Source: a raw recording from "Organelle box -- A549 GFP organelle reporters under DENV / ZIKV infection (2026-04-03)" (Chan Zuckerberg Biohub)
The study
An imaging collection of live A549 human lung adenocarcinoma cells. Each well carries one GFP-tagged organelle marker and is uninfected (two replicate wells) or infected with dengue or Zika virus, so that organelles can be followed over time in each condition.

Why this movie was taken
It is one of 9 Zika fields (well D4) with this marker; there are also 8 dengue and 17 uninfected fields. It was not chosen for what it shows and may be uneventful. Left: GFP-tagged RPL36, a ribosome marker, spinning-disk confocal, maximum projection that may not span the full cell depth; gamma 0.7, fixed contrast, brightest parts can saturate. Right: label-free phase of the same field, one plane, reconstructed from brightfield. 0.352 µm per pixel. Four frames, at 0, 6, 12 and 18 h after the first; filming began a few hours after virus was added (exact time and dose not given). No channel reports which cells are infected. Cells can move, divide or detach unseen between frames. Bleaching, drift and focus are uncorrected. Fields of one well may overlap and are not independent replicates.

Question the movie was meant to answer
In the Zika virus well, do the RPL36-GFP distribution and brightness, cell shape or cell number change over 18 h, and if so how, compared with uninfected fields?

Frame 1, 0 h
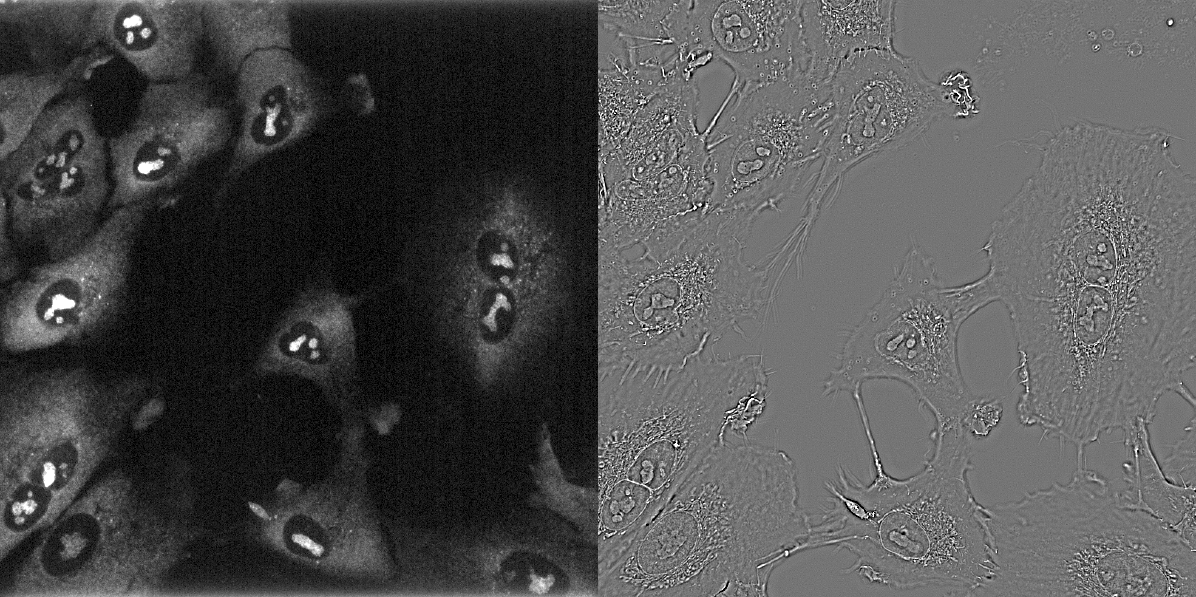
These A549 lung epithelial cells are making ribosomes, and RPL36-GFP marks both ends of that process. RPL36, a large-subunit protein, is made in the cytoplasm, imported into the nucleus and built into pre-60S particles in the nucleolus, which are then exported to join translating ribosomes. The tag follows that route here: nucleoli are brightest, the surrounding nucleoplasm is dark, and the cytoplasm carries a diffuse signal. That pattern fits ongoing subunit assembly, though a still frame cannot measure its rate, and some tagged protein may be unassembled; in HeLa cells, surplus ribosomal proteins enter nucleoli and are degraded unused [PMC1885954].

Zika's positive-strand RNA genome depends on these ribosomes. In other work, its replication compartments form from ER that gathers near the nucleus [PMC10754076]. The experiment asks whether infection shifts ribosome distribution or abundance, or costs cells.

At this early stage, most cells are flat and attached, with intact nuclei, packed together on one side and sparse elsewhere, linked by thin processes. Marker level varies between cells. Two cells have a pair of adjoining nuclei, one broad and dim, the other brighter and within the patch; a third has several nuclear profiles with fainter nucleoli. Uninfected wells contain such cells too, so this need not be viral. Small bright cytoplasmic puncta near some nuclei are unidentified. No cell shows a clear perinuclear zone cleared of ribosomes, and none can be called infected.

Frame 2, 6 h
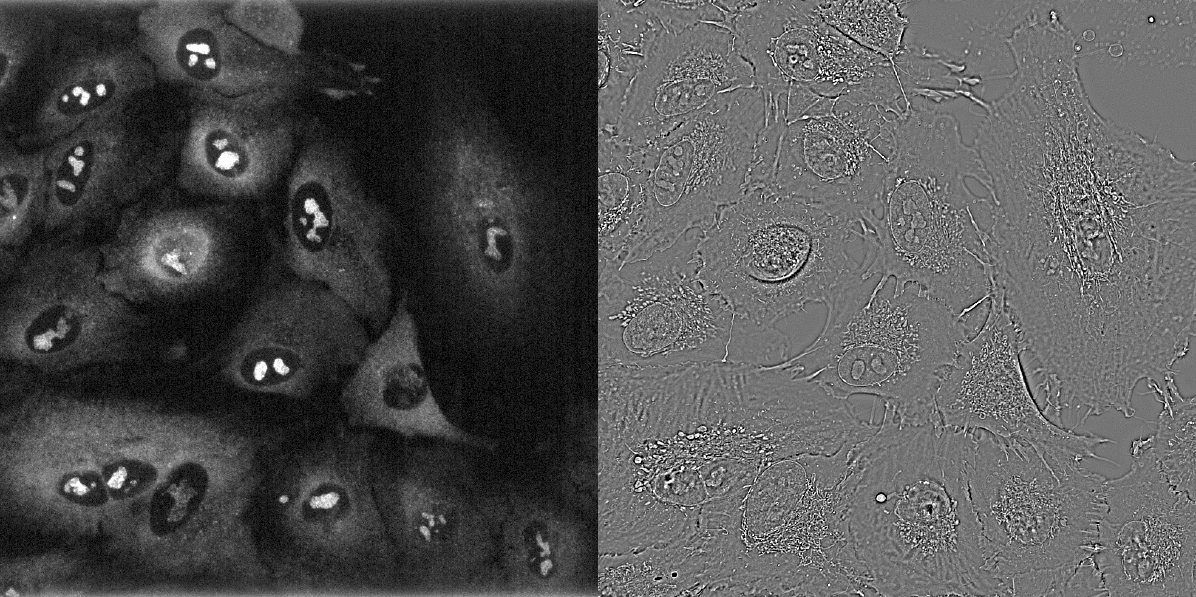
The cells have spread and moved into the open space, so the epithelial patch is still growing and shows no sign of cell loss. The binucleate cell of the patch has advanced some 20–30 µm, so this is real migration and not field drift. About 17 nuclei are now visible, against roughly 13 before; division, immigration or both could explain this, and six-hour gaps hide which. Most nuclei keep compact, bright RPL36-GFP nucleoli in dark nucleoplasm, arguing against widespread nucleolar disruption, and no perinuclear clearing of ribosomes has appeared.

One cell differs: its centre has rounded up in phase, and RPL36-GFP forms a bright perinuclear halo and veils the nucleus around a remaining irregular nucleolus. It may be thickening before mitosis or under stress; in a projection, cytoplasm above the nucleus would give the same veil without marker leaving the nucleolus. A triangular cell has faint nucleoli but cytoplasm more than twice as bright as a neighbour's; nucleoli coming apart before mitosis or re-forming after it could look like this. Vesicle-like granules have gathered in phase beside the nuclei of the binucleate cell. Haloed cells and cells with faint, fragmented nucleoli also occur in uninfected fields, so neither points to Zika.

The broad, dim cell now clearly shows only one of its two nuclei, so its identity or the second nucleus's fate is uncertain. The cell with several nuclear profiles is no longer recognisable.

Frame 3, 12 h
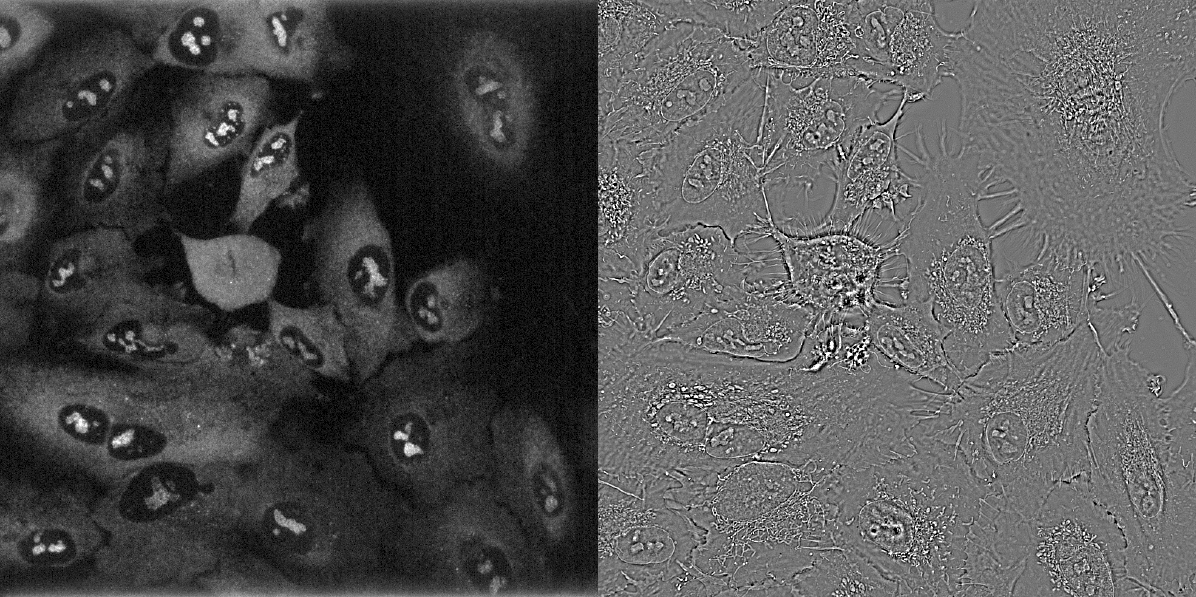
The patch is still proliferating, and one cell has been caught in mitosis. Its RPL36-GFP is nearly uniform, with no dark nucleus or bright nucleolus, as expected once the nuclear envelope has broken down and nucleoli have disassembled. The thin dark bar at its centre, about 11 µm long and 2 µm thick, is probably an edge-on metaphase plate excluding ribosomes, and in phase the cell has pulled inward, leaving retraction fibres. The veiled cell from 6 h lay nearby, but the two cannot be linked; had that cell been entering mitosis then, it would normally have finished by now.

About 22 interphase nuclei are visible, so division, immigration or both continue. Most keep clear nucleoli; their slight dimming could be bleaching or focus. No perinuclear ribosome clearing has appeared.

Beside the dividing cell, granular RPL36-positive fragments may be debris or ruffles. A neighbouring nucleus is bent, with strung-out nucleoli, around a granular juxtanuclear zone. A round body there, about 5 µm wide, is somewhat brighter in RPL36-GFP than the rest of its cytoplasm, so ribosomes are not excluded from it; organelles crowded at the cell centre could press the nucleus into this shape. Neither the fragments nor the bent nucleus can be assigned to Zika. The broad, dim cell again seems to hold two nuclei, so one was probably hidden at 6 h.

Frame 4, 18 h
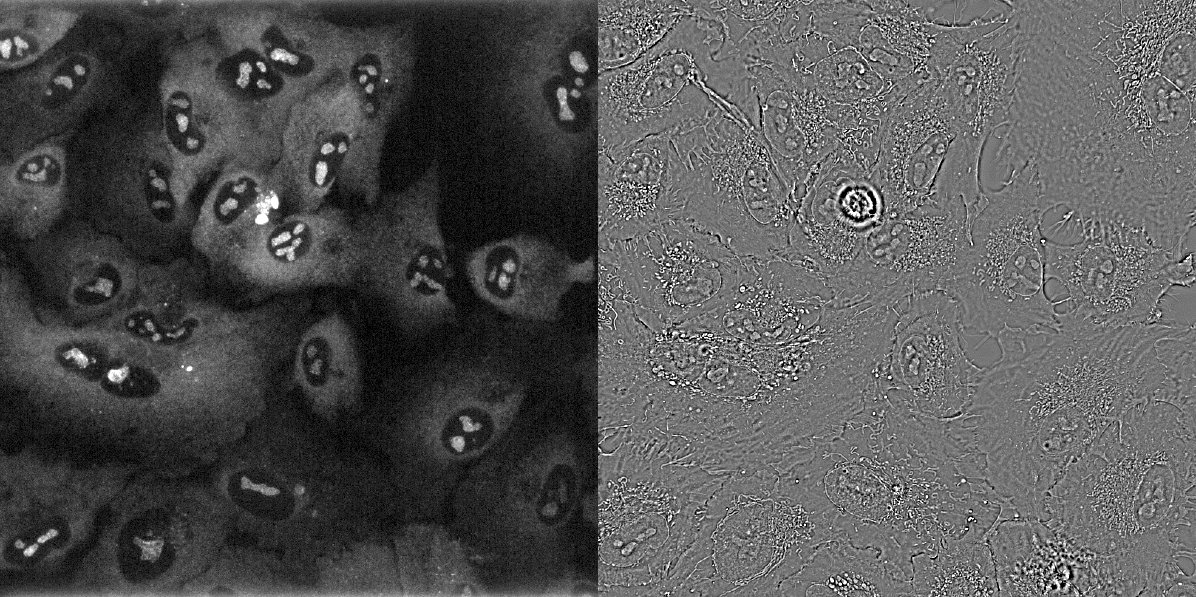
The patch still holds nuclei with compact nucleoli and shows no field-wide response to Zika. The mitotic cell has probably completed division: near its former site, two adjacent, bright cells now have dark nuclei with several compact RPL36-GFP nucleoli. That would mean envelopes re-formed and pre-60S assembly sites were restored, although other cells nearby are as bright and the six-hour gap leaves the parentage inferred. At the edge of the field a bright cell with no visible nucleus and coarse, dark-clumped phase texture may be another dividing or thickened cell, but it is cut off.

Between the two presumed daughters sits intensely RPL36-positive, clumped material that is round and refractile in phase, probably a dead-cell remnant lying on the layer. Its origin and cause are unknown. About 24 nuclei are visible, so any death has not reduced the population here.

Nucleoli in most cells remain distinct, with no progressive dimming, and most cytoplasm is evenly filled. The bent nucleus with strung-out nucleoli persists, but its notch has changed: where RPL36-GFP was bright at 12 h, a patch about 6 µm wide now carries roughly half the signal of the cytoplasm beside it, within the same granular zone. Organelles displacing ribosomes would do this. In Zika-infected glioblastoma cells, virus-altered ER largely lacks ribosomes [PMC8435300], so a replication site is possible, but nothing here marks virus, and a vaguer dim patch occurs in an uninfected cell.

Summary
Ribosome production links nucleolus to cytoplasm in these cells. RPL36-GFP enters nuclei, joins pre-60S particles in nucleoli, and leaves in subunits for translation, giving bright nucleoli, dark nucleoplasm and diffuse cytoplasm. Zika RNA must use the same ribosomes, in other work mainly at remodelled ER.

At 0 h the cells were flat, attached and unevenly packed. By 6 h they had moved into open space; one had a rounded centre and veiled nucleus, and a triangular cell had faint nucleoli but bright cytoplasm. At 12 h one cell was in mitosis, with nearly uniform RPL36-GFP, a probable 11 µm metaphase plate and retraction fibres. By 18 h two bright neighbours with distinct nucleoli lay near its former site, so they are probably its daughters, with nucleoli rebuilt. A bright, refractile clump between them is probably a dead-cell remnant. One bent nucleus faced a small juxtanuclear patch that was ribosome-bright at 12 h and ribosome-poor at 18 h.

Visible nuclei rose from about 13 to 17, 22 and 24, through division, immigration or both. Most interphase cells kept the same marker pattern.

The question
This movie answers partly. All four frames show bright nucleoli, dark nucleoplasm and diffuse cytoplasm in most interphase cells, without field-wide redistribution; the only distinct dim patch found beside a nucleus is in one cell at 18 h. Nucleolar brightness shows no progressive change, and mean signal rises by about a quarter as cells fill the field. Four uninfected fields behave alike: mean signal rises by about a quarter to two-thirds, cells spread to near confluence, nucleolar brightness holds, and nuclei counted by eye rise from about 14–21 to 29–37, a 1.7- to 2.6-fold gain against about 1.8-fold here. Mitotic cells, haloed cells, paired nuclei and cells with faint, fragmented nucleoli also occur uninfected. So no Zika effect on brightness, shape or number is detectable here. A second Zika field of the same well does contain several cells with lobed or fragmented nuclei and a refractile, clumped cell by 18 h; lobed nuclei also occur uninfected, and neither was scored blind. Infected cells are unmarked and one field cannot represent the well, so a subtle or single-cell effect remains possible.

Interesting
1. A binucleate cell in the dense part of the patch apparently persists through all frames, with vesicle-like granules near its nuclei conspicuous from 6 h. They could be lipid droplets, endolysosomes or virus-related vacuoles. Confidence is moderate in the persistence, low in their identity. Lipid and lysosome dyes, then viral envelope staining, would test this.

2. Nucleoli differ between neighbours: the triangular cell at 6 h has faint ones with bright cytoplasm, while the large nucleus beside the binucleate cell stays comparatively dim. Cell-cycle stage, ribosome assembly or tag expression may differ; uninfected fields contain faint, fragmented nucleoli too, so infection is not needed. The contrast is clear, its cause uncertain. Nascent-RNA labelling with fibrillarin and cell-cycle markers could separate these.

3. The bent nucleus with strung-out nucleoli at 12 h probably persists at 18 h, curved around a granular zone whose RPL36-GFP changes from brighter than the nearby cytoplasm to about half of it. Crowded organelles, faulty division or a virus-altered ER region, which largely lacks ribosomes in infected glioblastoma cells [PMC8435300], could explain it. Confidence is good in the dim patch, moderate that it is the same cell, low in the cause. Imaging ER, Golgi and lamin every few minutes, then staining double-stranded RNA, in infected and uninfected wells, would reveal its origin.

